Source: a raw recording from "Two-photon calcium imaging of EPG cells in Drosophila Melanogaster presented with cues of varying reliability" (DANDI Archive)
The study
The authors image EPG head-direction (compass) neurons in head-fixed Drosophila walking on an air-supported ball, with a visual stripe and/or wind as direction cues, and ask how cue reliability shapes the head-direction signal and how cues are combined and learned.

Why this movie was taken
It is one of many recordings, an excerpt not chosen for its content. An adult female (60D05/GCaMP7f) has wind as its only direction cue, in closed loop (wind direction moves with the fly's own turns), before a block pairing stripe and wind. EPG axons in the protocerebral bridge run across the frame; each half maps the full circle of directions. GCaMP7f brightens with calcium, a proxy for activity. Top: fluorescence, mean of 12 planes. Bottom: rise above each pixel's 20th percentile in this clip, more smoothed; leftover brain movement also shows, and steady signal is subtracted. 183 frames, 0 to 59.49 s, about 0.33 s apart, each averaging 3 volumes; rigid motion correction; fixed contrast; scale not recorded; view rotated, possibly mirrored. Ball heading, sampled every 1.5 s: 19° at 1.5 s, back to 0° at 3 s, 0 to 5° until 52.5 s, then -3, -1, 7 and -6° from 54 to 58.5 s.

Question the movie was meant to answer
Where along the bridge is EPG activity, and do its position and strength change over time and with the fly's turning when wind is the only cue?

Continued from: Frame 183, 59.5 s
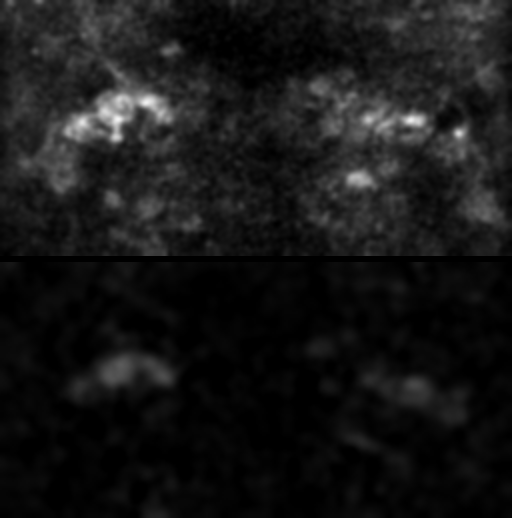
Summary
EPG neurons hold the fly's heading as one activity bump, copied in each half of the protocerebral bridge with a 22.5° offset between the copies (PMC9477501). Local excitation, broad inhibition and PEN input are known from other work to sustain and move it. Here the two copies shifted together along the bridge by about half a glomerulus by 2.0 to 2.3 s and swung back by 2.9 s, around a 19° ball excursion and return. The bump then dimmed in place and reached baseline by 6.9 s. Until 52.5 s, with heading within 5°, it flickered at nearly the same glomeruli, in brief episodes often one to three seconds apart, with fully dark phases such as 31.1 to 31.7 s and 49.4 to 50.7 s. Both halves switched together, so a shared drive of unknown origin probably sets bump strength. Tissue outside the bridge did not follow the flicker, so brain motion is an unlikely cause. After re-igniting at 52.6 s the bump regained full strength as the ball turned again. It leaned the way of the return turn at 54.6 to 55.2 s, relaxed at 56.9 s, and leaned again from 57.5 s to the end as it waned.

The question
Partly answered. EPG activity centres on two neighbouring glomeruli in one bridge half and one leading glomerulus in the other, as the 22.5° offset predicts, often with active flanks (0.0, 53.0 s). Strength changes greatly, from saturated (1.0, 55.2 s) to baseline (31.1 s), and is highest in the two periods when the ball turns; baseline subtraction hides steady firing. Position changes little. The clearest link to turning is the shift and reversal from 1.0 to 2.9 s; the matched leans from 54.6 to 59.5 s follow the sign of turns of 8 to 13° and support it. Heading is sparsely sampled and mostly constant, so tracking accuracy and lag cannot be measured, nor can wind anchoring be separated from self-motion or ring bias.

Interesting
1. The bump returns to nearly the same glomeruli after seconds at or near baseline (12.1, 26.8, 53.0 s). Wind input, weak persistent firing or ring bias could restore it. The return is fairly certain, its cause is not. In another wind-only recording of this fly the bump visits other glomeruli, so it is not locked to these. Switching wind off or rotating it during a silent phase would separate the rest.

2. Both copies gain and lose strength together while heading is constant (12 to 52 s), and the bump's shape and centre are on average the same at all strengths. This suggests that gain is controlled separately from heading. I am fairly confident of the flicker, since cell bodies and fibres do not share it, but not of its source. Leg video and ball speed, with an arousal-related signal imaged together with EPG, would test whether small movements trigger it.

3. The bump is brightest when the ball turns (0 to 3.6 s, 53 to 57 s), as in other flies, where intensity in the bridge rises with turning speed (PMC5440168). Only two such periods occur here, so I am moderately sure. Finely sampled turning and walking speed, aligned to bump strength, would show which drives it.

